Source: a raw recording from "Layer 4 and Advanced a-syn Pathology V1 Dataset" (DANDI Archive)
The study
Alpha-synuclein preformed fibrils, which seed Lewy-like aggregates, were injected into mouse primary visual cortex (V1), and neuronal calcium was imaged there in vivo: layer 4 at 3-6 months after injection, and another mouse line at a later stage.

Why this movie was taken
It is one of many runs collected to follow V1 activity after injection. It shows a live Scnn1a-Cre:GCaMP8s mouse at 4 months; the file does not say whether it received fibrils or was a control. The run is labelled DG, read as drifting gratings; stimulus times are not stored. Two-photon imaging of GCaMP8s, targeted mainly to layer 4 excitatory neurons; it brightens when they fire and does not label aggregates. Left: fluorescence, fixed contrast. Right: same field, dF/F above each pixel's 30th percentile in this clip, black 0% to white +84%; fine speckle is noise, embossed edges are tissue motion. Raw rate 10 Hz, 4 frames averaged, so 0.4 s per frame; 150 frames, 0-59.6 s, from raw frames 857-1456 of 1500. Averaging blurs fast events. Frames were rigidly aligned and smoothed; bleaching was not corrected. Depth and scale are not recorded; orientation may be rotated or mirrored. The clip was not chosen for its content.

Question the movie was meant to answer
Which labelled cells change in calcium signal during the run, when, and how are these changes distributed across cells and time?

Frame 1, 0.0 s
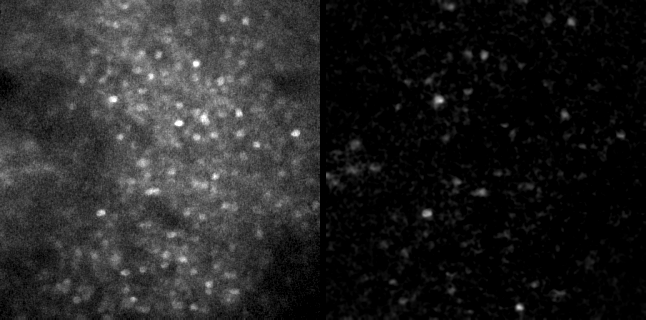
These are mainly layer 4 excitatory neurons of mouse V1, the cells that receive much of the visual thalamic input and pass it on, largely to layer 2/3. When one fires, calcium enters through voltage-gated channels and binds GCaMP8s, so somatic fluorescence reports recent spiking; inhibitory neurons, thalamic axons and any alpha-synuclein aggregates remain unseen. In healthy V1, gratings drive subsets of cells according to their orientation, direction and spatial preferences, while recurrent input, inhibition and arousal set how many respond. The run probes how that activity is distributed four months into the study, but with treatment and stimulus times unknown, it cannot by itself show an effect of fibrils.

At this moment activity is sparse. Dozens of compact somata sit in a hazy glow of labelled neuropil and out-of-focus cells, and the dim zones are probably vessel shadows or weakly labelled tissue. Only a handful of somata stand clearly above their own baselines, scattered rather than clustered, along with a fainter, diffuse rise in a patch at one edge that may be neuropil. Several of the brightest somata show little dF/F, so their brightness probably reflects high indicator expression or resting calcium, or sustained firing that the percentile baseline absorbs.

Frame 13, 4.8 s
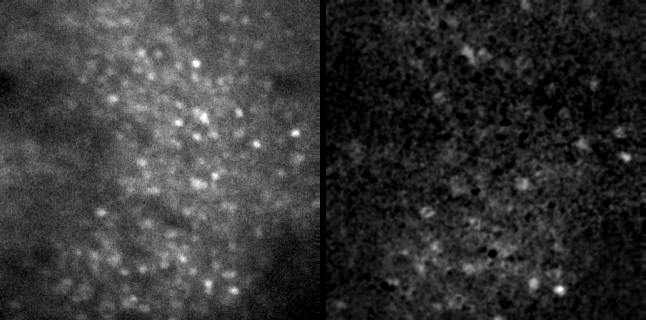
Individual layer 4 neurons take turns firing rather than rising together. One mid-field cell peaks at 0.8-1.2 s and declines to near baseline by about 2.4 s, a lower one flares within one frame at 3.2 s and is back by 4.4 s, and a third near the lower edge jumps at 3.6 s and is still raised at 4.8 s. Transients of about 1-2 s fit short spike bursts, while another soma stays elevated through about 3.2 s, suggesting more sustained firing. A mid-field cell toward one edge also rises from 4.0 s. Whether a grating drove any of them is unknown.

From about 3.6 s a diffuse rise appears in the lower tissue, and by 4.8 s it spreads. Part may be neuropil activity, but somata are losing contrast from 4.0 s, several fall below baseline as dark holes, and the formerly sustained cell has become a ring. The brain has therefore probably shifted in depth, which rigid alignment cannot correct, so the 4.8 s pattern is weak evidence for population recruitment or silencing. Movement of the animal could cause such a shift, but it is not recorded here.

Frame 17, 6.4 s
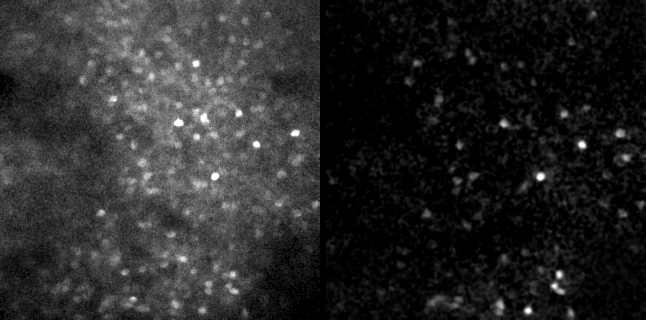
A scattered subset of layer 4 neurons becomes active once the tissue settles. The diffuse rise weakens sharply by 5.2 s, with a residue in the lower tissue until about 6.0 s, while the dark holes vanish and somata sharpen by 5.6 s. That recovery supports a transient depth shift at 4.8 s rather than population recruitment or silencing. The cell that looked like a ring is again a compact, raised soma at 5.6 s, then fades by 6.4 s, so its calcium probably stayed high through the shift.

At 6.0 s two well-separated mid-field neurons are strongly bright and stay high at 6.4 s, joined by a weaker third. The lower one jumps within one frame, but the other, the cell nearer the edge, had already been raised from 4.0 s and only re-brightens after a dip at 5.6 s. They are therefore active together without a clean shared onset. A tight group near the lower edge remains raised from 5.6 s. Many neighbours stay near baseline, so cell-specific spiking explains this better than refocusing, though refocusing may sharpen the apparent jump. Shared visual drive or an arousal change could contribute; neither is recorded here.

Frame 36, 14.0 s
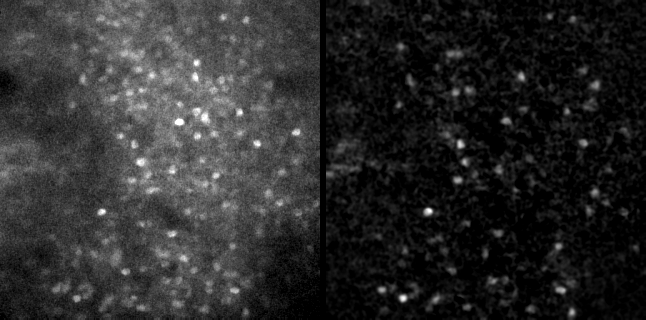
The active subset of layer 4 turns over rather than the whole population switching on. The two mid-field neurons that were bright at 6.0 s part ways: the lower is nearly at baseline by 8.8 s, while the other stays weakly raised through 10.4 s, is down by 11.6 s and is modestly raised again at 14.0 s. Being bright together therefore did not mean shared duration. The tight lower group fades, and a bottom-edge cell, strong at 8.4 s, eases steadily from about 10.4 s.

Other cells take over. One on the dim side, above the lower tissue, rises from about 8.8 s, sags near 11 s and is strong again through 14.0 s; another near the lower edge is bright from 10.4 s, dimmer at 11.6 s, then bright again. Such long, interrupted signals suggest repeated spiking. A neighbour raised weakly from 10 s peaks at 11.6 s and fades by 14.0 s. At 13.6-14.0 s, many scattered cells are modestly active.

The field-wide dip at 7.6 s and rise at 12.8 s span cells and background alike. Unlike at 4.8 s, somata keep their contrast, so a focus change is unlikely. Widespread neuropil activity, which in mouse V1 is strongly driven by gratings and coherent over at least 200 um (PMC5519560), is a plausible cause; a brightness change in the imaging is not excluded.

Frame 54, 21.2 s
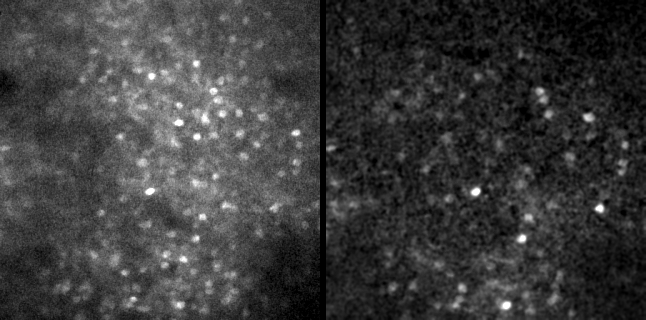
Layer 4 activity hands over again, and by 21.2 s it is concentrated in a few strongly driven, widely spaced neurons. The dim-side cell that was bright at 14.0 s is nearly at baseline by 15.2 s. Three others fire brief bursts at 14.8-15.2 s, two lower and one nearer the upper edge; they rise far above the local haze while somata stay sharp, so these are probably real.

A small upper group of neighbouring cells rises from 16.4 s. One member stays raised through 21.2 s apart from a dip at 19.2 s, while the others are clear at 16.8-17.6 s, fade, and recover, so proximity does not impose identical timing.

Between 20.0 and 21.2 s four cells brighten sharply. Two, lower-middle and near the edge, had been weakly raised on and off since 16.4 s; the other two rise from near baseline within a frame. The burst follows a field-wide dip at 19.6 s, and such dips have come at 7.6, 12.0, 15.6 and 19.6 s, about every 4 s. Other grating runs of this dataset show a similar 4 s rhythm, which a spontaneous run lacks. A grating cycle therefore probably paces part of the haze and perhaps this burst, though stimulus times are not stored.

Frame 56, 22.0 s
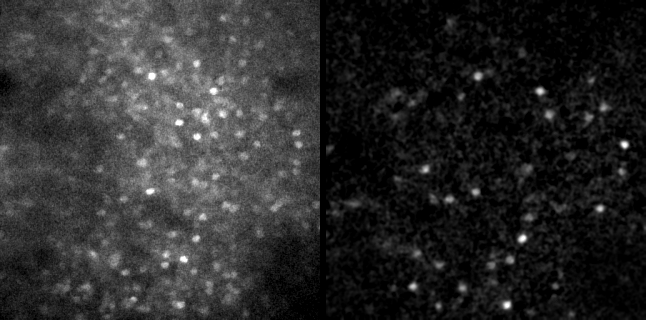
The four neurons that brightened together now diverge, so layer 4 activity is again being redistributed. The mid-field cell falls from strong to modest dF/F by 22.0 s, consistent with its spiking slowing or stopping and calcium being cleared. The cell near the edge also dims by 21.6 s, but the lower-middle and bottom cells stay bright. In mouse V1, GCaMP8s fluorescence falls by half within about 0.14 s (median) of a visual stimulus ending (PMC10060165), so those two probably keep spiking.

New cells join at different times. One near the edge brightens sharply by 21.6 s and remains high, a mid-field cell climbs in steps through 22.0 s, and an upper cell is clearly raised only at 22.0 s. In the upper group, one member strengthens while its immediate neighbour fades.

The haze drops at 22.0 s while these somata stay raised or brighten, so background rise cannot explain their signals. Somata kept their contrast as the haze came and went, which favours widespread neuropil activity over a focus change. Staggered timing could reflect different tuning or recurrent input.

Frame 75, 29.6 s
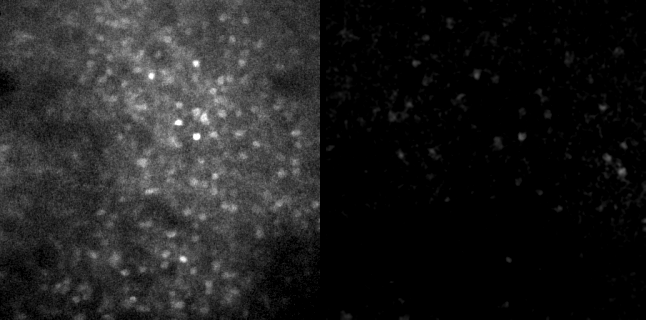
Layer 4 passes through its broadest activity so far and then empties. After a field-wide dip at 23.2-23.6 s, about two dozen scattered cells stand clearly above their surroundings at 24.4-25.6 s. The lower-middle cell, bright at 22.0 s, is weak by 23.2 s and only modest at 24.4 s even though the background has recovered, so its burst was ending. An upper neuron and the bottom cell both sag in the dip, then return to strong dF/F from 24.4 s; the upper one stays high through 26.4 s and the bottom one through about 27.2 s. With a fast-decaying indicator, this fits renewed and repeated spiking rather than slow calcium clearance. A middle cell toward one edge peaks at 24.8 s and largely fades by 27.2 s, while a lower cell is bright at 24.4 s, dimmer at 26.0 s and bright again at 26.8-27.2 s, probably from separate bursts.

By 29.6 s few cells remain raised, including a modest one near the edge. Some somata really have dimmed, but background falls too, especially in the lower tissue, after an upper-field haze at 28.4 s. Somata stay sharp, so the fall is not a focus change; it probably includes fading neuropil activity.

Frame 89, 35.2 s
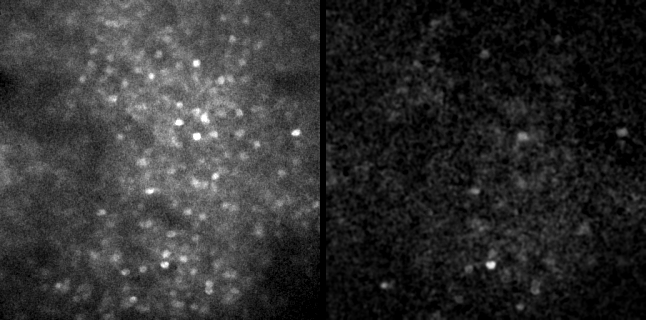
Layer 4 passes through a real lull, then a few widely spaced neurons resume strong activity one after another. Background has recovered by 30.4 s, yet no soma is strongly raised, and through about 34 s only a few cells at most stand clearly above their surroundings. The quiet at 29.6 s was therefore not only an imaging effect. Background dips again at 31.2-32.4 s, and weak activity could be hidden there.

A lower-middle cell is the first to fire strongly. It flickers weakly at 30.4-31.2 s, is back near baseline by 32.0 s, then jumps at 32.8 s and stays raised until about 34.8 s, which fits an abrupt burst followed by repeated spiking rather than a gradual build-up. A neuron near the edge becomes bright by 34.4 s and weakens by 35.2 s. One lower cell climbs from near baseline to strong dF/F between 34.4 and 35.2 s, as a dim-side cell below it also rises; these probably fired new bursts.

Staggered peaks argue against a single population event, though different tuning to a changing stimulus could also produce them. The mid-field cell's rise at 35.2 s is less certain, because surrounding haze blurs it.

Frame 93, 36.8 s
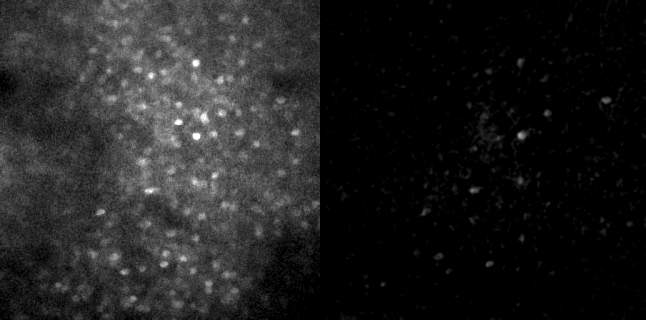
A mid-field layer 4 neuron now clearly fires, while the lower burst winds down. The mid-field cell, doubtful at 35.2 s, is bright and compact at 35.6 s although the surrounding haze has dropped, and it stays raised through 36.8 s. Its rise was therefore not just haze, and repeated spiking probably sustains it. The lower cell fades stepwise to modest dF/F by 36.8 s. GCaMP8s can decay faster than this, so its spiking probably tapered rather than stopping at once, although the falling background exaggerates the loss.

The dim-side cell stays bright only to 35.6 s and is faint by 36.0 s, a shorter burst, while the earlier edge neuron also subsides. At 36.4 s another edge cell, an upper-middle cell and a lower one brighten, and all remain raised above their surroundings at 36.8 s despite a renewed background drop, which favours cell-specific activity. The background swings leave somata sharp, so focus change is unlikely; fading neuropil activity is plausible, and the drop does not show that somata across the network were silenced.

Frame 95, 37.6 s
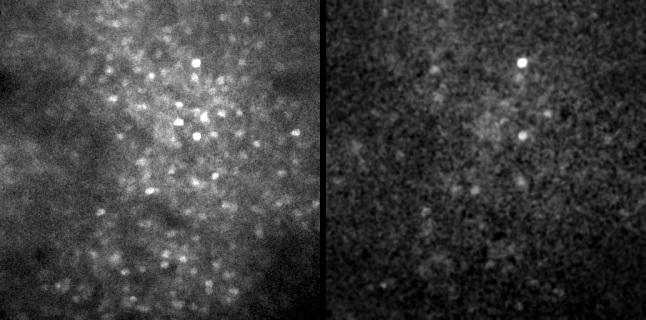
One upper layer 4 neuron becomes the most strongly raised cell in the field, while the mid-field neuron stays active. The upper soma is faint at 36.8 s, brighter at 37.2 s and far above its neighbours at 37.6 s. Background recovers over the same 0.8 s, but this cell's gain is much larger, so accelerating spiking is the likely cause. Nearby somata do not follow to the same degree, which argues against a shared burst.

The mid-field cell remains compact and gains a little more than its surroundings, so its spiking probably continues and may even increase. The edge cell active at 36.4-36.8 s is near background by 37.2 s despite the recovery, so that decline is real. Several other scattered somata become modestly raised at 37.6 s.

The field-wide rise is the largest of the clip so far. Somata keep their contrast and the rise is proportionally similar in dim and bright tissue, so refocusing is unlikely. It follows the 36.0-36.8 s lows as earlier rises followed theirs, so widespread neuropil activity, perhaps paced by the gratings, is the better guess. A local haze beside the mid-field cell persists and could also be neuropil or out-of-focus activity.

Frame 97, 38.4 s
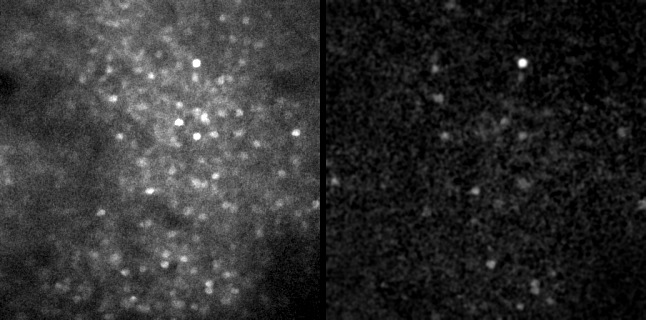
The upper layer 4 neuron keeps firing strongly while the mid-field cell's activity runs down. The upper soma remains far above baseline through 38.4 s although the background falls sharply, so its calcium is probably sustained by continued spiking; because it is at or near the top of the display range, smaller changes in its rate would be hidden. The mid-field cell drops stepwise to modest dF/F, and falls relative to its surroundings too, so its spiking is probably slowing, though the background loss exaggerates the fall.

Other cells join weakly. A soma toward the dim side appears at 38.0 s and persists, and by 38.4 s one lower cell and a nearby close pair rise against the falling background, which favours new spiking. The upper cell's immediate neighbour is raised only briefly, clearest at 38.0 s.

The haze beside the mid-field cell fades with the rest of the background. Somata remain sharp throughout, so a neuropil component is likelier than a focus change.

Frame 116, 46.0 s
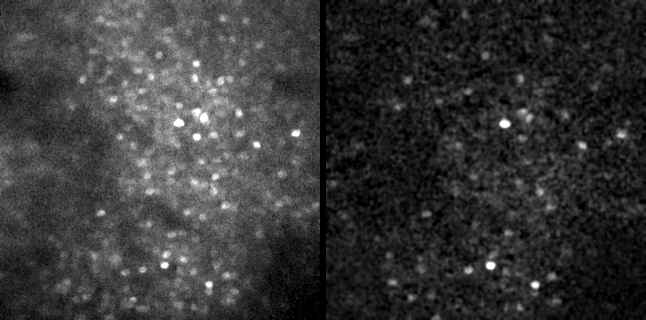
Strong activity passes from the upper layer 4 neuron to two lower cells, then to a mid-field cell. The upper soma runs down to modest dF/F by 39.6-40.8 s, recovers partly at 41.2-41.6 s and is near baseline by 44-45 s, so its spiking wound down unevenly. Its immediate neighbour brightens at 44.8 s, when the upper soma is near baseline, again showing that adjacency does not impose shared timing.

The lower cell that rose weakly at 38.4 s is strong at 40.8 s, only modest by 43.2 s, and strong again from 43.6 s, probably separate bursts. One of the close pair becomes very bright by 42.8 s, and both lower cells are still bright at 46.0 s, consistent with repeated spiking.

The mid-field neuron is modest at 43.6 s, then climbs steeply to a peak at 45.2-45.6 s and is still bright at 46.0 s, when two cells toward the edge also stand out. Staggered onsets fit differing tuning or recurrent input. The uneven background swings, including a deep dip at 39.6 s, leave somata sharp, so they probably reflect neuropil activity rather than focus.

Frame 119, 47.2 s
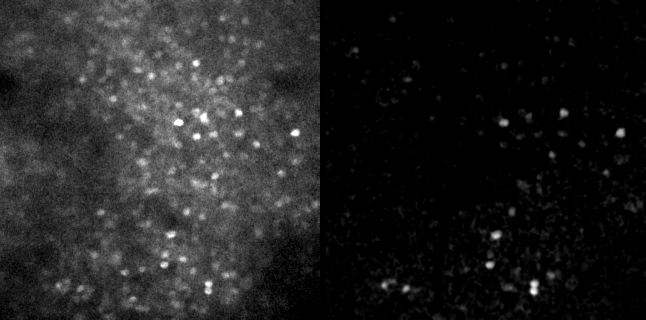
Layer 4 activity changes hands again within about a second, as the mid-field burst winds down and other cells start firing. The mid-field neuron stays very bright through 46.4 s, then falls to modest dF/F by 47.2 s. One of the two strong lower cells also dims, and one of the two edge cells fades. Their spiking has probably slowed, though a simultaneous background drop exaggerates the losses.

A lower-middle soma, near baseline at 46.0 s, is bright by 46.8 s. A cell to one side of the mid-field neuron strengthens over the same period, and the other edge cell rises by 46.4 s. All three still stand above the falling background at 47.2 s, although the last two have dimmed, which favours new spiking. Near the lower edge, the other strong cell dips at 46.4 s and recovers by 46.8 s, as a soma touching it switches on. The two then stay bright together, perhaps through shared input, although slight tissue motion could mix their signals.

The abrupt darkening, deepest in the upper field, leaves somata as sharp as before, so it is not a focus change. Widespread neuropil activity has probably subsided, while the active somata show that firing has not stopped across the network.

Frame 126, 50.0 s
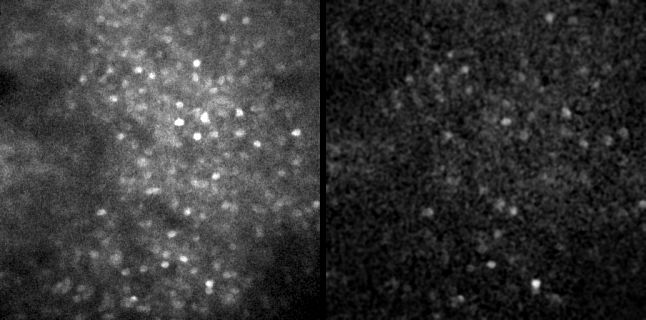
The touching pair of layer 4 neurons now separates, and other cells fade or start firing independently. Both pair members stay raised through the background low at 48.0 s, but by 48.8 s one has dropped while its neighbour remains among the brightest cells through 50.0 s. Any shared input therefore did not keep them firing equally long, and motion mixing alone does not explain both signals.

The lower-middle soma and the edge cell bright at 47.2 s are weak by 48.8 s although the background has recovered, so their spiking had really slowed. A soma above the lower-middle one is strong at 48.4-49.2 s and then eases, consistent with a short burst; a close neighbour is clearer from 49.2 s. A bottom cell brightens by 49.2 s, and two top-edge cells turn on in sequence from 48.4 and 49.2 s.

At 50.0 s many upper somata look modestly raised within a diffuse rise. Somata stay sharp, so refocusing is unlikely; neuropil activity surrounding and overlying them could lift their signals, so this is only weak evidence that the individual cells were recruited.

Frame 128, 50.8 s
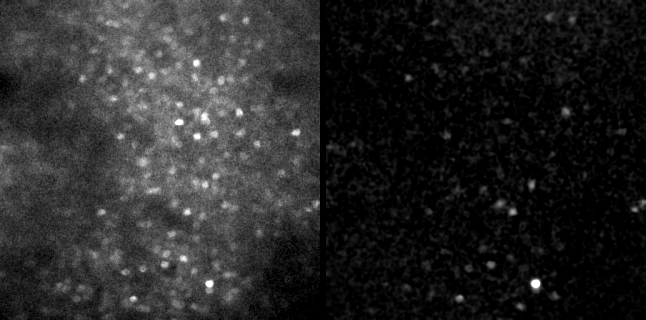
One neuron of the former touching pair keeps gaining calcium while most of the field dims, so it is probably still spiking, perhaps faster. It was already among the brightest cells at 50.0 s and is stronger still at 50.8 s, despite a steep background fall.

A mid-field soma, near baseline at 50.0 s, switches on at 50.4 s and is only modestly raised at 50.8 s, consistent with a brief burst. A soma beside the faintly raised edge cell also appears at 50.4 s and persists. Both onsets run against the background, which favours new spiking. The two lower-middle neighbours remain raised, whereas the mid-field cell clear at 50.0 s fades, a loss the background drop exaggerates.

The modest upper-field signals collapse together with the tissue around them, supporting the view that their rise at 50.0 s was largely shared background, probably neuropil, rather than each cell's own burst. This drop is likewise not evidence that somata were silenced.

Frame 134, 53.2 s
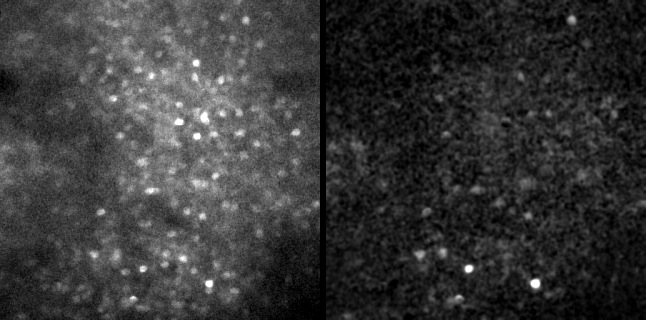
Layer 4 activity again narrows to a few strongly driven cells, and a new one joins the neuron that outlasted its touching partner. That neuron stays at or near the top of the display range through 53.2 s, probably by continued spiking, although changes in its rate could be hidden. A lower soma, only faintly raised at 51.2 s, jumps to strong dF/F at 51.6 s, eases by 52.8 s and is strong again at 53.2 s, perhaps through a second burst, though the rising background contributes.

The two lower-middle neighbours fade to faint by 51.6 s as a third cell beside them becomes clear and persists. Two neighbouring lower somata emerge by 52.0 s, when the background is deepest, which favours new spiking. A mid-field cell fires briefly at 52.4-52.8 s, then weakens despite background recovery, while a top-edge cell strengthens through 53.2 s.

The background low at 52.0 s comes about 4 s after the one at 48.0 s, matching the spacing of many earlier dips, and the late diffuse rise leaves somata sharp. Neuropil activity, perhaps paced by the gratings, is therefore likelier than focus recovery.

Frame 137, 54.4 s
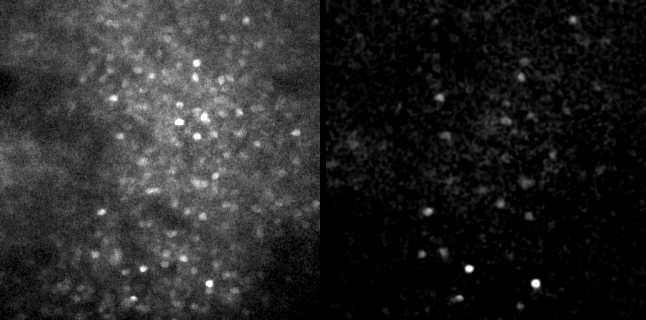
Two lower layer 4 neurons keep dominating the field while a small, scattered set of weaker cells takes over around them. The neuron that outlasted its touching partner and the lower soma that re-brightened at 53.2 s both stay near the top of the display range through 54.4 s, although background falls steeply. Continued spiking is therefore likely, and the lower soma's second rise was not just background recovery.

Two cells toward the dim side gain against that fall: one above the lower tissue brightens from 53.6 s, and an upper one switches on at 54.0 s and persists, which favours new spiking. Another upper soma peaks at 53.6 s and then eases, while a bottom cell is strong at 53.6-54.0 s before dimming, consistent with short bursts.

The two neighbouring lower somata and the top-edge cell weaken, but background loss exaggerates this. That loss is deepest in the lower field and leaves somata sharp, so it probably reflects subsiding neuropil activity rather than a focus change, and the lower somata that stay bright argue against general silencing.

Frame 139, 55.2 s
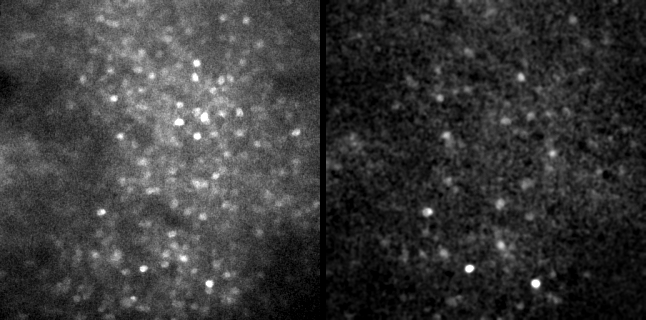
Layer 4 keeps its two dominant lower neurons active while weaker activity shifts among the cells around them. One of the two, and the dim-side cell above the lower tissue, dip at 54.8 s and recover by 55.2 s, the first to near the top of the display range. The other dominant neuron stays at the top throughout, so whole-field motion is not an obvious cause and the dips may be brief pauses in spiking.

Two lower-middle neighbours become active in sequence: one appears faintly at 54.8 s and fades by 55.2 s, when the soma just below it brightens. The second cell stands clearly above the rising background, favouring new spiking. A mid-field cell toward the edge also strengthens, though background contributes.

The upper dim-side cell, the top-edge cell and the bottom cell lose ground to the rising background, the bottom one most, so their bursts were easing or ending. The rise is widespread but leaves somata sharp, so neuropil activity is likelier than focus recovery.

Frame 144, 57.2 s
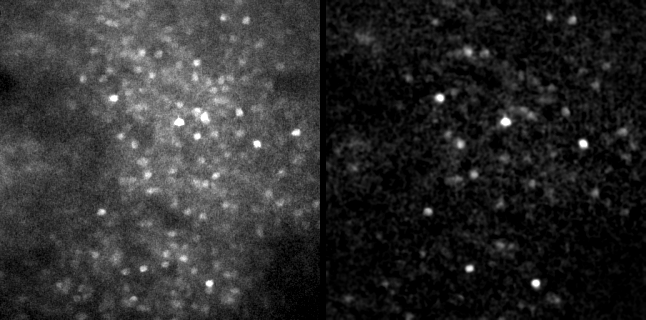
Layer 4 activity shifts from the lower tissue toward the mid and upper field, where three well-separated neurons reach strong dF/F by different routes. A mid-field soma, modest at 55.2 s, climbs steadily through 57.2 s, consistent with accumulating calcium from repeated spiking. One toward the dim side stays modest until it jumps at 56.8 s, while one near the opposite edge emerges at 56.0-56.4 s and becomes strong only at 57.2 s. Their staggered rises against a falling background favour separate increases in spiking over focus change or a single population event.

Of the earlier dominant cells, the dim-side neuron above the lower tissue runs down after 55.6 s and one lower soma eases at 57.2 s, but the other stays bright. The mid-field cell toward the edge and the lower-middle soma also fade, though background loss exaggerates these declines. Weaker onsets continue: a mid-field soma gains as its close neighbour fades, and two top-edge cells become clear from 56.4 s.

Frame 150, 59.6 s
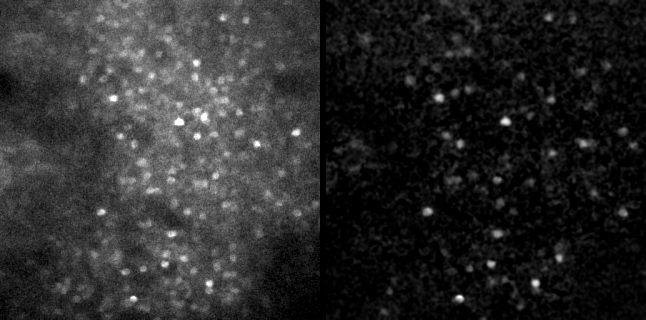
Layer 4 activity moves partly back into the lower tissue as the three strong mid- and upper-field neurons wind down unequally. The edge cell, last to become strong, declines most, falling steadily from 58.0 s to about half its peak by 59.6 s. The dim-side one eases slowly, and the mid-field one stays strongly raised through 59.6 s, probably by continued spiking. Of the two dominant lower somata, one is faint by 58.0 s; the other holds until 58.8 s, then eases.

New activity starts cell by cell: a lower-middle soma builds from 58.8 s, another lower cell is clear at 59.2 s, and a bottom cell jumps at 59.6 s as an upper-field haze at 58.8-59.2 s clears. The dim-side neuron above the lower tissue also regains strength from 58.0 s. Somata stay sharp during the haze, so neuropil activity is likelier than a focus change.

Across the clip, strong somatic firing is scattered and rotating, never engaging the whole labelled population. A shared background rhythm of about 4 s runs beneath it and probably reflects the gratings; without stimulus or treatment records, neither tuning nor a fibril effect can be inferred.

